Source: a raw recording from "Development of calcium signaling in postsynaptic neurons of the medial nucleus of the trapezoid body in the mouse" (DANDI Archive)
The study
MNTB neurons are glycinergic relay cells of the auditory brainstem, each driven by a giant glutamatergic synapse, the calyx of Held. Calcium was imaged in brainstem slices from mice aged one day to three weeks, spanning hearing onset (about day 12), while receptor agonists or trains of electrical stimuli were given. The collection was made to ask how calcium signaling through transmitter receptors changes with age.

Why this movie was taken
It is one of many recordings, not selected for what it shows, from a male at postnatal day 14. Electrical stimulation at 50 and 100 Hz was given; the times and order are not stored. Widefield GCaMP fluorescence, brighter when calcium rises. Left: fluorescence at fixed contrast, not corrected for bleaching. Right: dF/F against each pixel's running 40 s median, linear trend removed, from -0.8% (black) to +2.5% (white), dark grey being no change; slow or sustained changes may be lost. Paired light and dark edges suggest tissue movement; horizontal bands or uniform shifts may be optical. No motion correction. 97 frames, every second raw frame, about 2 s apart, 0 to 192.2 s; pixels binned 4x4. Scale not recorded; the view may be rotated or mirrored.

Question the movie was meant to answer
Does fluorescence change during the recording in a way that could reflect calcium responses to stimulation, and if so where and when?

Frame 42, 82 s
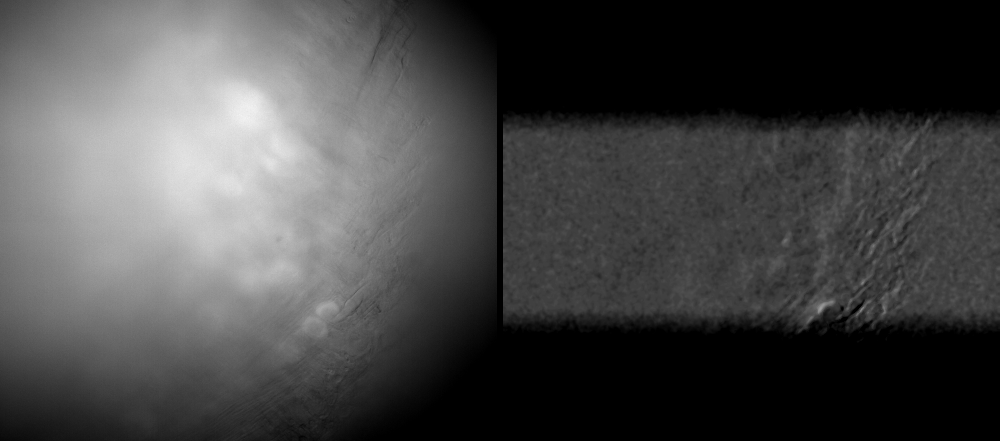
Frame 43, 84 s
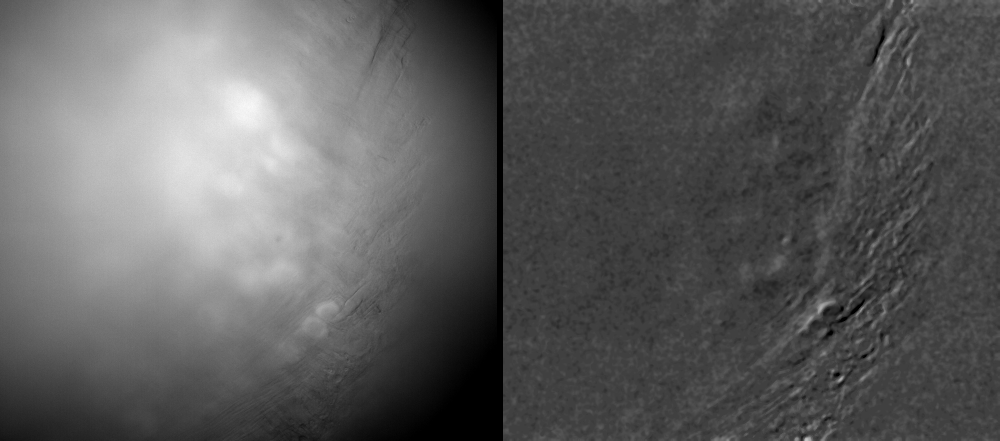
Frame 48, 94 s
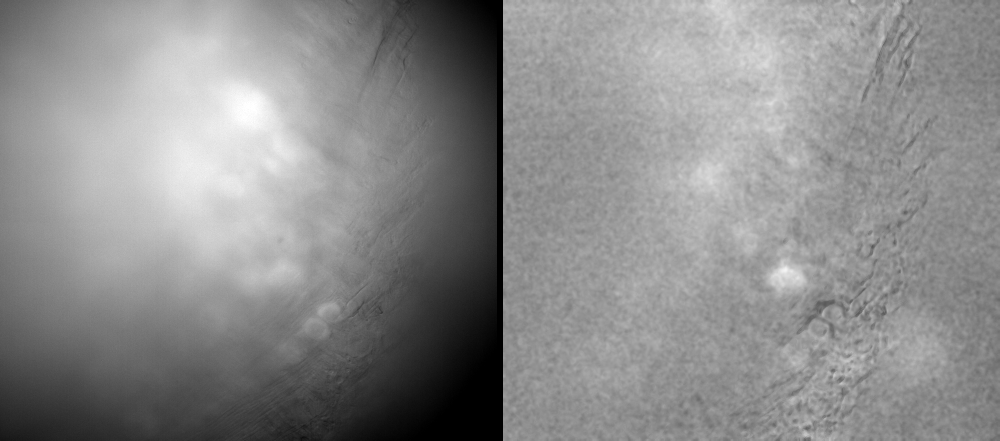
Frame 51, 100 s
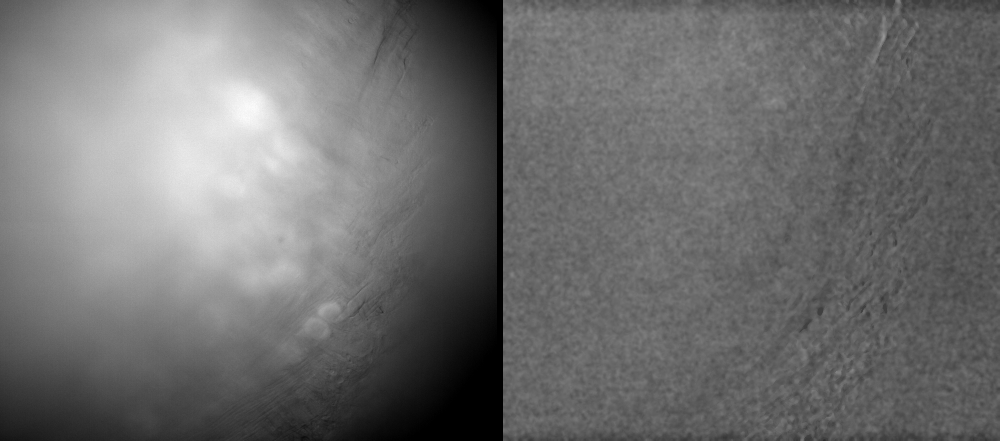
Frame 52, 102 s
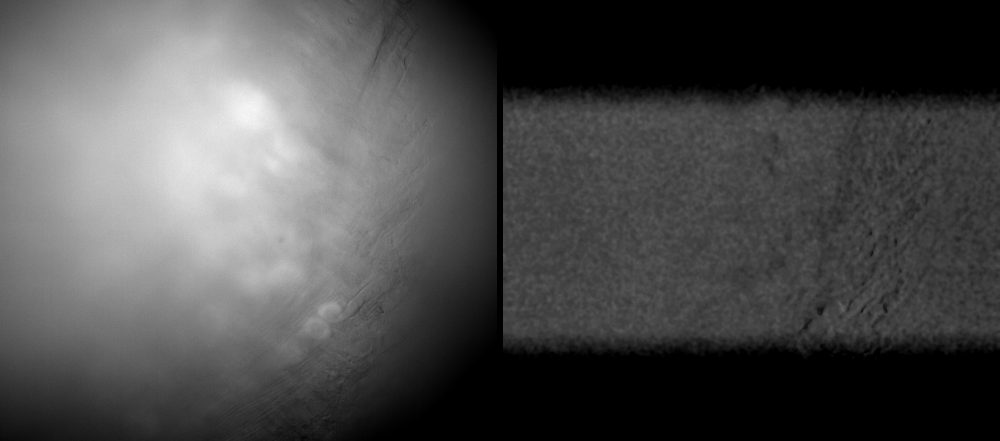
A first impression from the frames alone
One transient rise and fall at 92 to 96 s that fits a multi-cell calcium response. Seen: a compact patch without an opposing dark edge is present at 92 s, stronger at 94 s (about 0.8% above nearby tissue in the notes) and gone by 98 s. The labelled tissue glows at 94 s and fades by about 110 s. Known: calyx-driven spikes can load MNTB somata with calcium. Inference: a stimulus train recruited several cells. The notes also report abrupt changes in two other recordings over the same stretch (one a slice jerk), so a shared stimulus or a shared disturbance is possible.

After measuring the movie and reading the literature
One brief calcium-like flash in several brainstem patches
In one two-week-old mouse brainstem slice, nine small spots brighten together once for about five seconds and switch off quickly, as expected if calcium entered neurons during a burst of electrical stimulation, although the stimulus times were not recorded.

What cannot be tested comes first. There is no stimulus log, no TTX or receptor blocker and no unstimulated control, so the cause of this event is inferred.

MNTB neurons fire when fibres from the opposite cochlear nucleus are driven, and firing lets calcium in. The first reader picked out one event at 92-96 s as such a response. The event is real: 1 event in 97 frames, with 2, 7 and 9 bright patches at 92, 94 and 96 s, and at most one in any other frame. The strongest stands 0.69% above its surround after registration, against noise of 0.024%. Six of the nine patches sit on clearly bright baseline structure and could be cell bodies; three do not.

Movement is the main worry, because the largest shift in the movie comes at 88 s, just before the glow. Yet similar shifts at 34 and 44 s give no bright patches, and all nine sites stay positive at 96 s after gradient and focus terms are removed. Three dark blobs at 94 s show that some motion residue remains. The patches are in the untransformed left panel too, so the running median did not make them.

Several measurements narrow the first reader's account. The two sharply focused somata do not respond, so responders are mostly softer, probably deeper cells. Part of the glow reaches the far edge of the field, so scattered light or lamp change may contribute. The glow ends by about 102 s.

A calcium rise is likely (about 90%), and a 5 s train is the likeliest cause (about 78%). The paper used 5 s trains imaged at 1 Hz, and raw frame numbers put onset about 120 s into acquisition. Two other recordings change near that time, but neither repeats the event cleanly: dark blobs outnumber bright ones in one at the lower threshold, and the other has a jerk of several pixels. That makes 0 clean and 2 mixed of 5 movies. The response is also far below the paper's P14 averages of 6.5 and 12.6%, and only one event is seen for two listed frequencies.

Responses of this kind are the subject of the source paper, PMC13679670 (Fig. 5 captions, Table 3), so nothing established here is new. The only loose end is timing: 2 of 9 patches peak early and 5 of 9 are clearly still rising at 96 s. Depressing and facilitating inputs are known in gerbil and shrew, but one event sampled every 2 s cannot test that link. The full-rate stack with a stimulus log could.

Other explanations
1. Spontaneous or movement-triggered synchronous calcium event: about 12%. For: movement at 88-90 s comes first; no log; one event only. Against: about 5 s duration fits a train.

2. Movement or focus shift alone: about 6%. For: largest shift step in the movie is at 88 s; three dark blobs at frame 48. Against: shifts of 0.79 and 0.62 px at 34 and 44 s give no bright blobs; 9 of 9 sites survive regression at frame 49; no dark blobs at 47 or 49; the shift goes on after the patches vanish.

3. Lamp or camera step: about 2% for the patches, since it cannot make local contrast; it may explain part of the field-wide glow (far-left edge 1.21%).

4. Autofluorescence or swelling: about 2%, disfavoured by the offset within 2 s.

Direct or antidromic activation and non-calyceal input are versions of a stimulus response and cannot be separated here.

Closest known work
Nearest, opened: PMC13679670, the source paper. Same: GCaMP6f responses of MNTB neurons at P14 to 50 and 100 Hz trains. Differs: population means, P7 example traces, larger amplitudes. Left as new: nothing established; only the unequal patch timing in one event.

Also opened, passages only: PMC13197447, electrophysiology in gerbil and shrew; calyceal input depresses and non-calyceal input facilitates in trains. A possible cause of early-peaking versus ramping cells, but other species and a different measurement.

Not opened (abstract in search): PMC7935943, GECI versus GEVI population signals in brain slices.

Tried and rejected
A second train in this movie: no frame outside 47-49 has more than one bright blob; template correlation elsewhere peaks at 0.39 (the template is frame 48 itself, so its own score is circular). Slow brightening of the brightest patch from about 180 s, one blob at frames 96-97: ramps during drift, not counted. Contrast at 32 s (0.15%): band-affected frame. My first reading that rec_16244242 is a clean repeat: withdrawn after counting dark blobs.

Could processing have made it? The running median and linear trend affect only the right panel; the patches are equally present in the left panel, which has neither. Registration cannot make them, as they are also in unregistered frames. Every-second-frame sampling can hide a brief response and blurs timing. 4x4 binning and lack of background subtraction lower contrast. The 0.15% threshold was chosen after seeing the event; 0.12 and 0.20% give 11 and 7 blobs. Display exponent 1/1.2 was chosen by matching the right panel (slope 1.06).

